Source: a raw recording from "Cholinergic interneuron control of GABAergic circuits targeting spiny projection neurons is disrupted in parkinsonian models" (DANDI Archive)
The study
The authors compare striatal circuits in control and Parkinson's-model mice, asking how cholinergic interneurons act through GABAergic interneurons on spiny projection neurons.

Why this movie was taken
It is one of many repeated trials measuring electrically evoked acetylcholine release in both groups; it was not chosen for what it shows. It comes from a Parkinson's-model mouse (mouse 2, slice 3, field 3, trial 3; the metadata keywords include dopamine depletion). A live 280 µm sagittal slice of striatum is imaged by two-photon microscopy with GRAB-ACh3.0, a membrane sensor that brightens on binding extracellular acetylcholine. Left: fluorescence, fixed contrast. Right: dF/F against the 3 s before the pulse, from -20% (black) to +150% (white), on the same scale in every clip. The scanned disc is 50 µm across (0.13 µm per displayed pixel); the corners and central dot are unscanned. The clip has 212 frames over 10.84 s, about 51 ms apart. A single electrical pulse is logged at 4.95 s, from a bipolar electrode outside the field. Frames are smoothed in space and over three frames in time; fine flicker is photon noise. Motion and bleaching are uncorrected. No cells are labelled.

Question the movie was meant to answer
Does the acetylcholine signal in this field change around a single electrical pulse, and if so, when, where, by how much and for how long?

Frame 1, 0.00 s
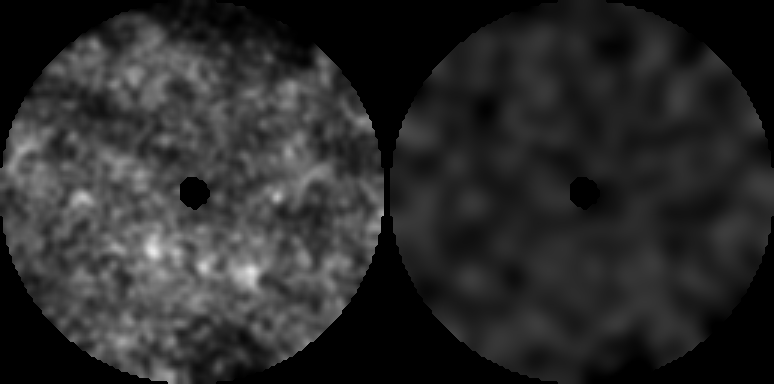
This is striatal neuropil, a dense felt of spiny projection neuron dendrites, glial processes and fine axons, including the heavily branched axons of cholinergic interneurons. These interneurons are only a few percent of striatal neurons, yet they fire spontaneously and supply most local acetylcholine. Their varicosities release it, acetylcholinesterase clears it quickly, and in between it can act on muscarinic receptors on projection neurons and on nicotinic receptors on GABAergic interneurons and dopamine axons. Where dopamine axons are lost, the D2-receptor brake on cholinergic cells weakens, so release may be altered, although one field cannot show that. The coming pulse should excite cholinergic axons directly, and perhaps inputs that drive them, testing how much transmitter they release together.

Now, almost 5 s before the pulse, the tissue is at rest. GRAB-ACh3.0 fluoresces in a fine mottle across the membranes of the field, with brighter spots that reflect sensor density as much as acetylcholine. The dim patches at the margins are probably cell bodies, vessels or fibre bundles with little sensor membrane. dF/F lies near zero throughout, its faint blotches consistent with photon noise, so no local release stands out. Because dF/F is relative, any steady acetylcholine tone is hidden in the baseline.

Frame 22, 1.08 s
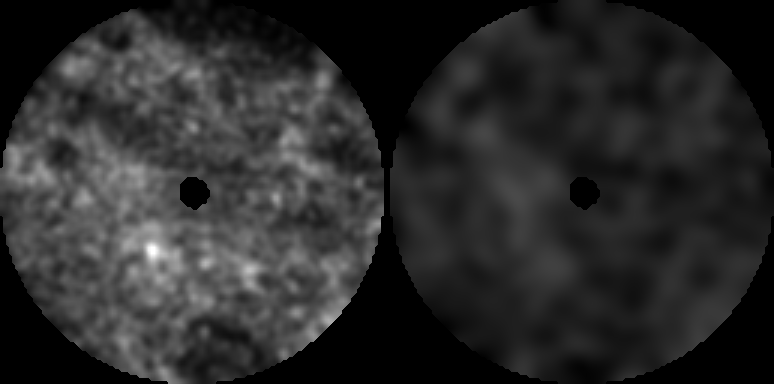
A stretch of this neuropil begins to raise its acetylcholine signal at the very end of the first second, almost 4 s before the pulse. Until about 1.0 s the cholinergic axons produce no clear transient: dF/F stays within a few percent of zero, and its mottle rearranges from frame to frame as photon noise would.

Then an elongated patch between the unscanned centre and the left side, roughly 9 by 25 µm, rises from about 2% at 0.98 s to 6% at 1.03 s and 14-17% at 1.08 s, while the rest of the field stays near 2-3%. The raw GRAB-ACh3.0 signal rises by the same amount there. The patch is broader and more coherent than any flicker so far, and the tissue has not moved by more than about 0.1 µm, so noise and movement are poor explanations. It is probably spontaneous release, perhaps from several varicosities along one or a few branches of a pacemaking cholinergic interneuron, with acetylcholine spreading a few micrometres before esterase removes it. No axon is labelled, so the source is a guess.

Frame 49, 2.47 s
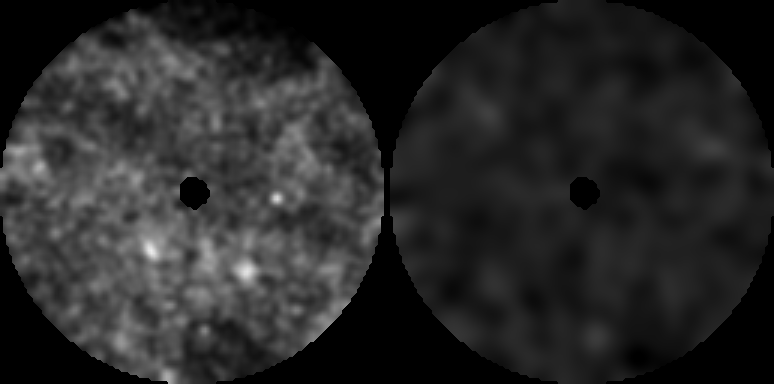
The neuropil has completed one local, spontaneous acetylcholine transient and is quiet again by 2.47 s. The patch beside the centre grows to about 20% over roughly 250 µm² (about 10 by 34 µm) at 1.13 s, with spots above 30%, while the surrounding neuropil stays near 2%. It then loses area, retreating toward its upper end: its average falls to about 12% by 1.23 s, 7% by 1.39 s and 4% by 1.44 s. A rise within about 100 ms and a fall over the next 300 ms suit a short burst of release cleared by esterase and diffusion, and the tissue shows no shift or loss of sharpness able to mimic it.

One cholinergic interneuron, or a short length of its axon, probably released without its neighbours joining, since most of the field did not respond. A smaller, weaker patch near the same upper end, about 14% over 70-80 µm² at 2.00-2.05 s, could be a second release, but it barely exceeds the noise. By 2.47 s dF/F is close to zero throughout. Other asynchronous release may continue below detection, adding to a steady tone that the baseline hides.

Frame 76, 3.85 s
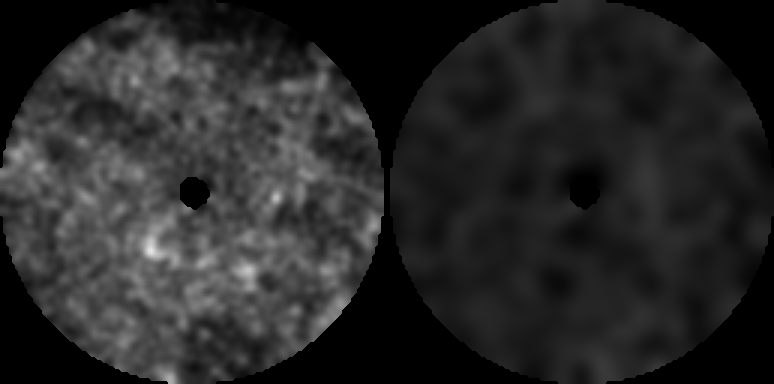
The cholinergic axons show no further resolvable release, and the neuropil is at rest about 1.1 s before the pulse. From 2.47 to 3.85 s, dF/F stays near zero, and its faint light and dark blotches do not hold their place from one view to the next, whereas a release site should brighten and then fade in one spot. The stretch beside the centre that was active at 1.1-1.4 s stays silent, so whatever released there did not do so again at a visible level in this interval.

This whole interval falls within the 3 s used as the baseline, so its average is near zero by construction. The quiet therefore argues against large, brief acetylcholine transients, not against steady tone. Cholinergic interneurons in slices usually keep pacemaking, and here scattered, unsynchronised release with rapid esterase clearance is probably mostly too small to rise above the noise. A response to the pulse would have to exceed this flicker of roughly 10%.

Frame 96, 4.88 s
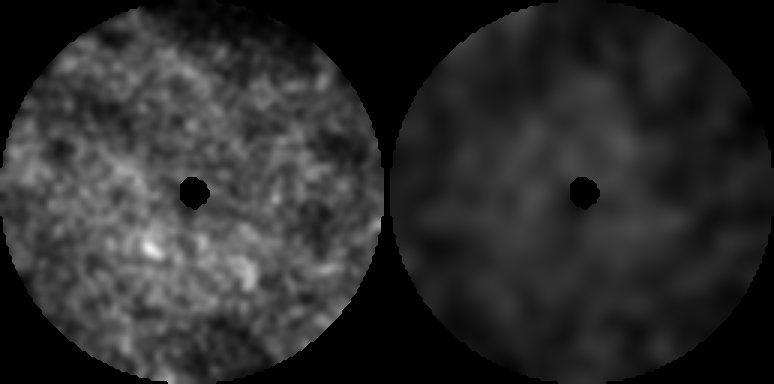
The cholinergic axons stay without resolvable synchronous release until at least 4.73 s, with only shifting noise in dF/F. By 4.88 s the neuropil has changed: GRAB-ACh3.0 rises roughly 15-25% over a broad, continuous region around and above the unscanned centre, while much of the margin stays near baseline. This is wider and more coherent than the earlier flicker, so it is probably the start of an acetylcholine rise, with many varicosities releasing together.

Its label precedes the logged pulse by about 70 ms, but this does not show release before stimulation. Three-frame smoothing mixes in the following frame, whose scan may include the pulse and the first milliseconds of release. If that scan spirals inward, the centre is sampled later than the rim, so the central bias need not mark a release hotspot. A spontaneous event or tissue movement remains possible; the next frames should show whether the rise grows and spreads.

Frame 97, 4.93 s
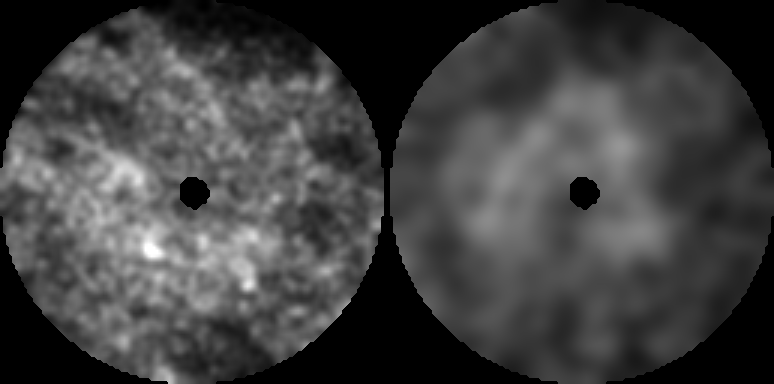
The cholinergic axons are now releasing acetylcholine together, and the rise at 4.88 s proves to be the leading edge of that response. GRAB-ACh3.0 climbs within one frame to roughly 40-75% around the unscanned centre, and more weakly, about 10-30%, across much of the margin. Fixed structures in the raw signal brighten without obvious displacement, which weakens the movement explanation.

The likely cause is the pulse firing many cholinergic axons at once, with calcium entry emptying vesicles from scattered varicosities faster than esterase can clear the transmitter. The strongest patches, beside and above the centre, grow where faint brightening had already appeared, while neuropil just below the centre lags. Varicosity spacing could produce this unevenness, but so could noise. The weaker rim may still partly reflect scan order. The label remains 20 ms before the logged pulse, and temporal smoothing still blends in later signal, so neither true onset nor peak can be read here.

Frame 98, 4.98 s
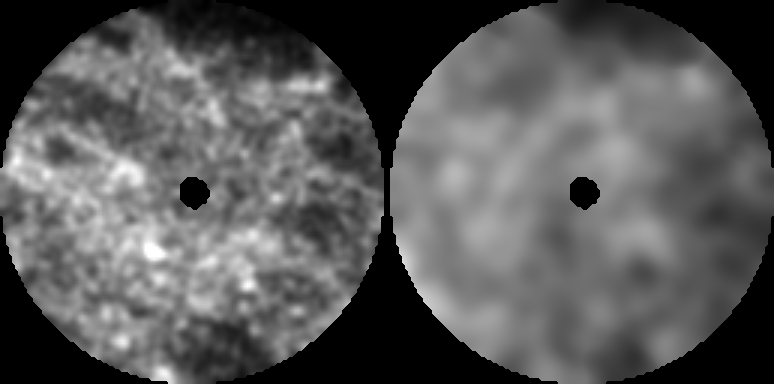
Acetylcholine release now engages the whole neuropil, as expected if the pulse fired many cholinergic axons together. GRAB-ACh3.0 stands at about 45-70% over most of the field, averaging 56%, with patches near 100%. The largest gain is in the outer neuropil on the left, which climbs from about 25% to nearly 75% in one frame, while the areas around the centre that rose first gain much less. The earlier central bias was therefore probably mostly scan order and smoothing, not a central release site spreading outward.

Some unevenness remains: the right margin reaches only about 35%, perhaps because fewer active varicosities lie there. The dim structure at the upper edge looks almost unresponsive in dF/F, but the display damps dim areas. Its raw signal has already risen by about a quarter, so acetylcholine reaches what sensor membrane lies in or around it. Fixed structures brighten in place, so movement is an unlikely cause. Release still outpaces esterase clearance, or the sensor is still catching up with it; the peak is not yet established.

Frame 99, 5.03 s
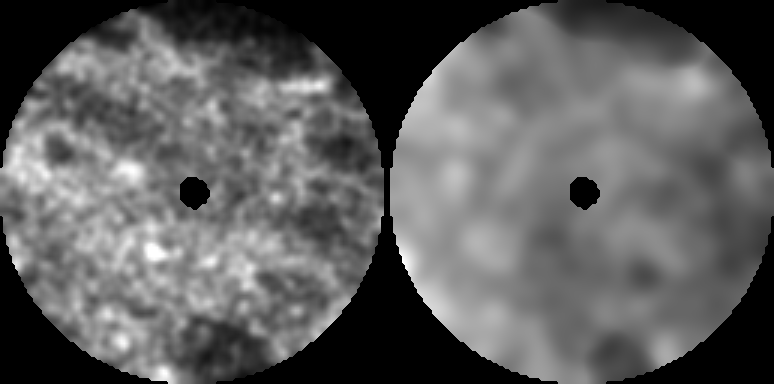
The acetylcholine rise is levelling off about 80 ms after the logged pulse, suggesting that the synchronous burst of release is largely over and that clearance is beginning to balance what remains. GRAB-ACh3.0 stays at roughly 50-75% over much of the neuropil, averaging 62%. Around the centre it is flat or slightly lower, with the patches above and beside it softening, while the left rim still climbs to about 90%, with spots above 100%. If the rim is scanned earlier in each frame, that late gain is probably the same peak read with a lag, though stronger release there is possible.

A few bright patches on the left and upper right hold their place, as clustered varicosities might, but neighbouring frames share data through smoothing, so this is weak evidence. A rounded area near the lower edge, dim in raw fluorescence, also responds less, to about 45%, perhaps a cell body with little sensor membrane. The dim upper-edge structure has by now gained more than 40% in raw signal, so it too takes part. The sensor's own unbinding may prolong this phase beyond the free acetylcholine.

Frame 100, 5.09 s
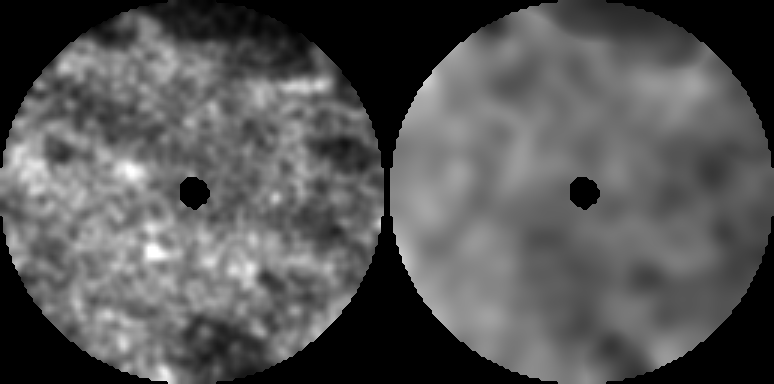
Acetylcholine clearance now outpaces release, and the response has turned downward about 140 ms after the logged pulse. GRAB-ACh3.0 falls from an average of 62% to 53%, with most of the neuropil at about 40-65% and the area just below the centre near 45%. The left rim, still climbing in the last frame, drops too, from about 90% to 75%. This supports reading its late gain as the same peak seen with a scan lag. A lag alone cannot explain why the left stays above the right margin, which is near 40%, so release or sensor response probably differs between them.

The single pulse likely emptied its vesicles in one brief burst, after which esterase and diffusion lowered the free transmitter; muscarinic autoreceptors may also curb further release, though nothing here tests that. The bright patches on the left fade and flatten, as expected if acetylcholine is spreading and being broken down, but noise reshapes them as well. Because the sensor takes time to unbind, free acetylcholine has probably fallen further than the signal.

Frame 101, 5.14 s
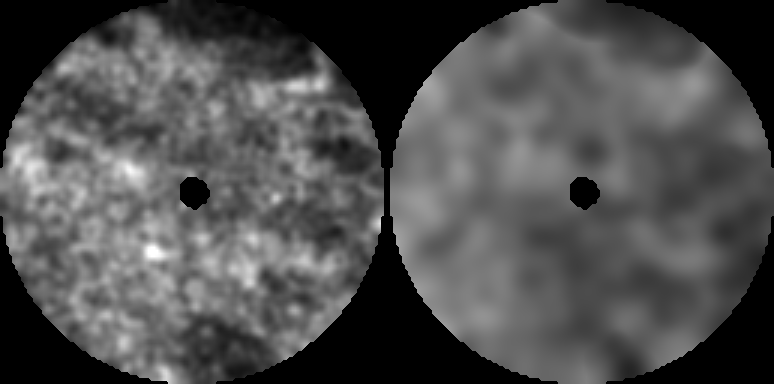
Acetylcholine clearance continues to outpace release about 190 ms after the logged pulse, and the decline now reaches nearly the whole neuropil. GRAB-ACh3.0 drops to roughly 35-55% over much of the field. The left rim falls from about 80-90% to 60-70%, and parts of the right side reach only 15-30%. No second rise appears, so there is no sign of a later synchronous burst from the cholinergic axons, although low-level release could be hidden in the decay.

A curved patch in the lower right neuropil stays near 50% while its surroundings darken. It could mark a stretch of axon with more release or slower clearance, but smoothing and noise could also preserve it. The new dim spot just above the centre is probably noise. The left side remains higher than the right during the fall, supporting a real difference in release or sensor response. Esterase probably does most of the clearing, with slow sensor unbinding stretching the visible decay.

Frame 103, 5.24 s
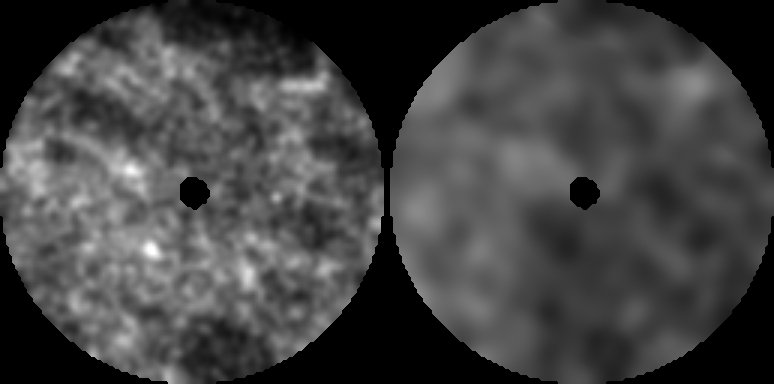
Acetylcholine clearance continues, and the neuropil has fallen to half its peak, about 200 ms after levelling off. GRAB-ACh3.0 now averages 31%, reading about 20-40% over most of the field, near 15% below the centre, and about 35-50% on the left. Esterase and diffusion probably cleared the free transmitter sooner than this, with sensor unbinding setting part of the visible decay. No renewed rise points to further synchronous release.

One patch in the upper right, a few micrometres across, fades much more slowly. It peaked near 90% and still holds about 63%, while the neuropil around it has halved from 55% to 27%. It has kept its place since the peak, so stronger local release, slower clearance or locally different sensor behaviour is possible. It sits on a bright strip bordering a dim structure, but a shift of 0.1 µm, about as much as the tissue moves here, would change it by only about 2%, so movement does not explain it. The curved lower-right patch is now breaking up and fading, which weakens its case as a distinct release site.

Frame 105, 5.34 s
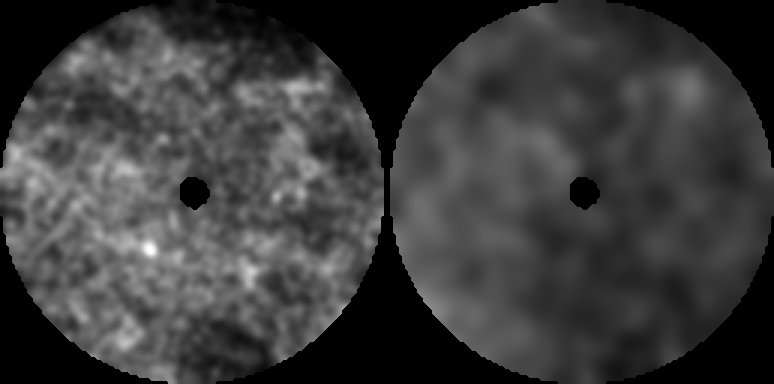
The neuropil is still shedding acetylcholine signal, but more slowly, as expected when the drive for clearance shrinks with the transmitter left. About 390 ms after the logged pulse, GRAB-ACh3.0 reads roughly 15-30% over most of the field and 30-40% on the left. It is losing about 4% per frame, against about 9% soon after the peak. Esterase probably governs much of this time course: in other striatal slices, an esterase-inhibiting drug prolonged GRAB-ACh3.0 responses to single pulses [PMC13449880]. Sensor unbinding and weak continuing release could also shape the tail.

The upper-left rim drops most, so the left-right difference narrows. This is what proportional decay from unequal peaks would give, and it needs no difference in esterase activity. The patch beside the centre thins into an arc, a change noise could cause. The upper-right patch finally falls below half its peak, to about 43% on average, roughly 80 ms later than the neuropil around it. That fits a larger and more slowly decaying local response.

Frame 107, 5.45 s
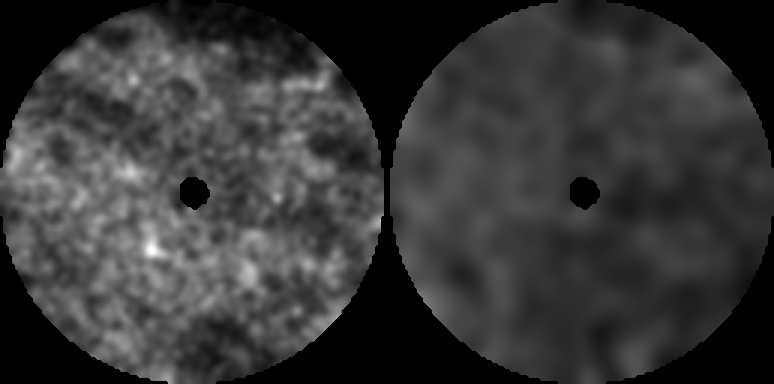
Acetylcholine signal continues to drain from the neuropil and, about 500 ms after the logged pulse, is nearing the level where baseline flicker begins to hide it. GRAB-ACh3.0 now reads roughly 10-25% over most of the field and 20-30% on the left, while neuropil just right of the centre is down to about 6%. The remaining elevation is broad and mostly positive, unlike the patchwork around zero before the pulse, so recovery is incomplete. Esterase has probably removed most of the evoked transmitter, leaving slow sensor unbinding or a little residual release to sustain the tail.

The upper-right patch falls to about 35% and softens, joining the general decay. It therefore looks like a larger and slower response than a lasting local source. The arc beside the centre also dissolves, supporting noise as its cause. A dim spot deepens near the lower-left rim, but it is no larger than earlier flicker. No second synchronous release appears.

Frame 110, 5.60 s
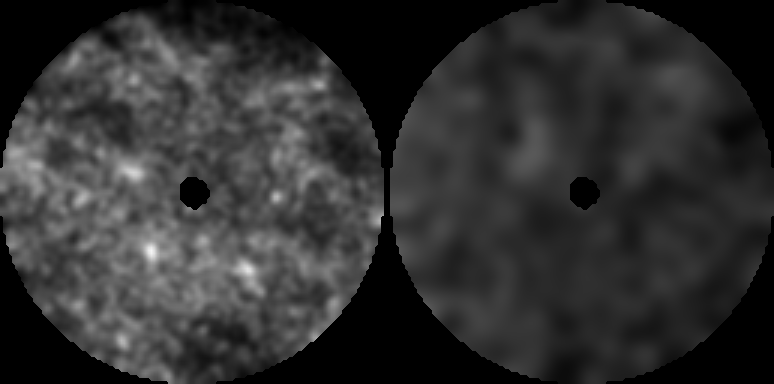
The neuropil has lost most of its evoked acetylcholine signal about 650 ms after the logged pulse, and recovery is slowing toward baseline. GRAB-ACh3.0 now reads roughly 5-15% over most of the field. The left side, which held 20-30%, falls to about 15-20%, so the left-right difference shrinks as its larger response decays. The upper-right patch sinks to about 20-25%. Free acetylcholine is probably near its resting level, with slow sensor unbinding or weak tonic release sustaining the remainder.

One curved strip about 6 µm long, above and left of the centre, runs against the trend. It falls with its surroundings to about 21% by 5.50 s, then climbs to 32% at 5.60 s, while the field average drops to 10%. Asynchronous release from a short stretch of cholinergic axon could do this. The tissue as a whole shifts by no more than about 0.1 µm, too little to produce such a gain, but the strip is small, sits beside a darkening spot and is only slightly stronger than the largest resting flicker, so noise may account for it. No field-wide second release appears.

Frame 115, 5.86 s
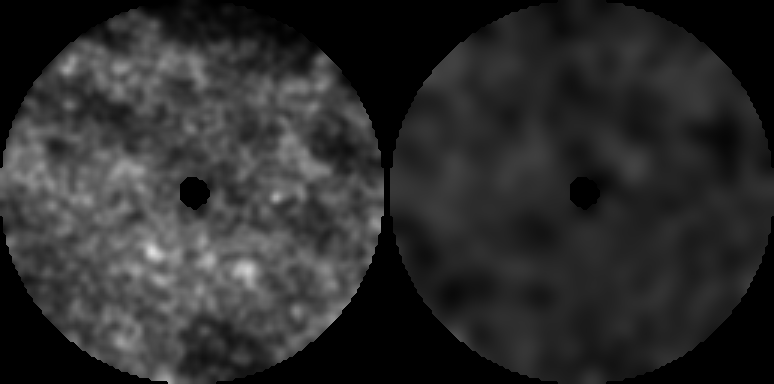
The neuropil has nearly finished clearing its evoked acetylcholine signal about 900 ms after the logged pulse. GRAB-ACh3.0 reads roughly 0-10% over most of the field, averaging about 5%, and dark blotches near or below zero are again mixed in, so any remaining transmitter signal is about as small as the resting flicker at any one place. The left side has lost most of its excess, which fits a larger response decaying in proportion.

The curved strip weakens from about 30% to under 20% by 5.75 s, then broadens and fades to about 10-15%, never spreading or recurring. A brief local release cleared by esterase would behave this way, but so would a chance fluctuation carried over neighbouring frames by smoothing. The tissue neither shifts nor loses focus measurably, so movement is the least likely cause.

The dark patches on the left could suggest reduced tonic release, perhaps a pause in pacemaking, but they change place and stay local, so noise is likelier. No second synchronous release appears.

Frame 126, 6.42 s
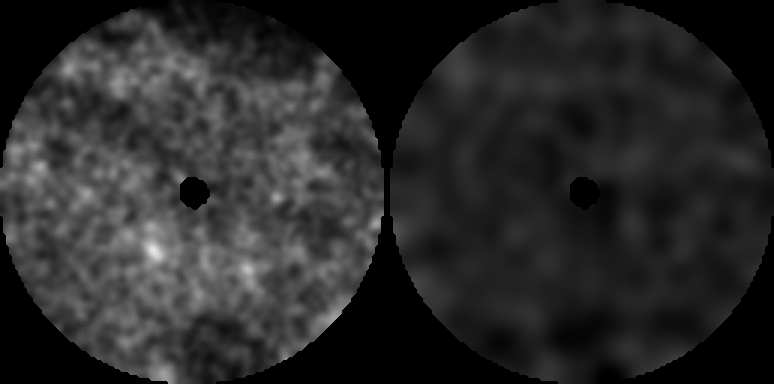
The neuropil is returning to rest through a small, slow tail, so the evoked acetylcholine response is over locally, to within noise, by about 1-1.5 s after the logged pulse. Most of the field reads within roughly 10% of zero, and the left side hardly stands above the right. Averaged over the whole field, however, GRAB-ACh3.0 holds at about 3-4% from 6.0 to 6.3 s and about 1% at 6.42 s, against about -1% just before the pulse. Slow sensor unbinding, a little residual transmitter or slightly raised tonic release could each sustain that remnant.

A patch a few micrometres wide, above and to the right of the centre, reaches about 25% at 5.91-5.96 s, weakens, returns to about 20% at 6.16-6.22 s, then is gone by 6.32 s. Repeated small release from a few varicosities is conceivable, but the patch changes shape and barely exceeds the flicker.

By 6.42 s the neuropil near the lower edge dips slightly below baseline. A post-stimulus pause in cholinergic firing could lower tonic acetylcholine, but the dip is local, averages only about -3% and lies around a dim structure with little sensor signal, so noise is likelier.

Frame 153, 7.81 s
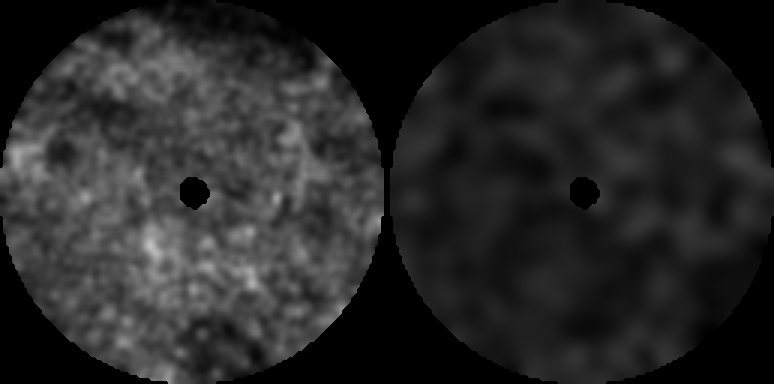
The neuropil stays at rest from about 1.5 to 2.9 s after the logged pulse, with no second synchronous acetylcholine release and no sustained undershoot. GRAB-ACh3.0 stays within roughly 10% of zero over nearly the whole field, and its light and dark blotches rearrange from view to view. The dip near the lower edge at 6.42 s has largely gone by 6.68 s, which further weakens the idea of a local pause in tonic release. A small patch above and left of the centre at 6.88 s is likewise absent by 7.09 s, and the faint right-sided patches at 7.81 s are no stronger than earlier flicker.

Cholinergic interneurons have probably resumed, or never stopped, their unsynchronised pacemaking, with esterase keeping each small release below detection. A brief field-wide pause in firing could also go unseen, because slow sensor unbinding from the evoked response may have covered it and the tone it would lower may be small.

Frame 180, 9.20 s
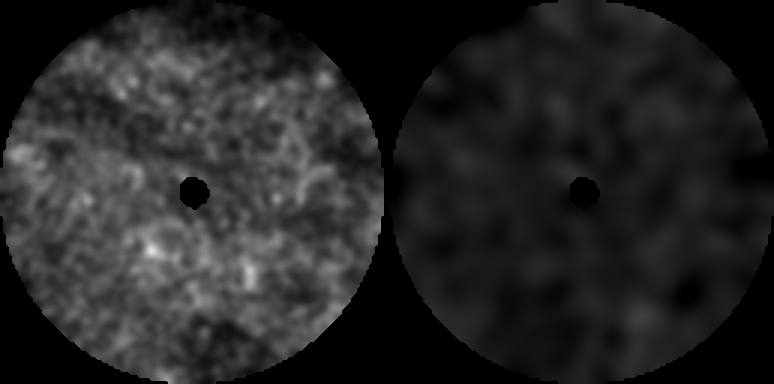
The neuropil stays at rest from about 2.9 to 4.25 s after the logged pulse, so the cholinergic axons gave one field-wide release and no later rebound. GRAB-ACh3.0 remains within roughly 10% of zero over nearly the whole field, with no lasting local elevation. A patch near the upper-left margin reaches about 20% at 8.73 s but is absent at 8.53 and 8.94 s. A small release from a few varicosities could do that, but it is no stronger than the largest resting flicker, so noise is as likely.

The field average has slipped to about 3% below the pre-pulse baseline. That need not mean lower acetylcholine tone: the signal was already sinking before the pulse, from about +3-4% at the start to about -1%, and the present level continues that slow slide, as bleaching of the sensor would. Allowing for it, tone is probably about what it was before, although a change of a few percent could hide in the trend. Pacemaking probably continues, too scattered to resolve here.

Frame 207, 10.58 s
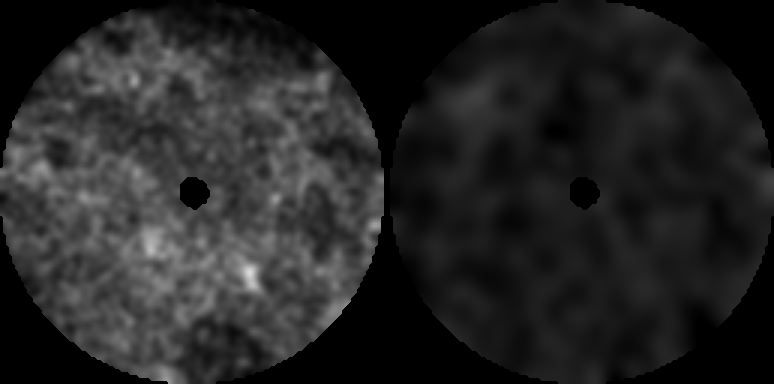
The neuropil stays at rest to about 5.6 s after the logged pulse, and the cholinergic axons show no late synchronous release. GRAB-ACh3.0 remains within roughly 10% of zero over nearly the whole field, on an average about 3% low that fits slow bleaching. An oblique streak near the dim band at 9.86 s is absent by 10.12 s, and a patch in that area reaches perhaps 15-20% only at 10.58 s. Neither exceeds the usual resting flicker, so noise explains them as well as release from a few varicosities.

Over the whole trial, one pulse produced one field-wide acetylcholine response, preceded by one local spontaneous transient at 1.1-1.4 s. The evoked response averaged 62% at its peak within about 100 ms, fell by half some 200 ms later and reached the local noise by 1-1.5 s. Synchronous release followed by esterase clearance probably explains this, with sensor unbinding stretching the decay. Direct axonal firing and synaptic recruitment cannot be separated here, nor can one trial show what dopamine loss changes.

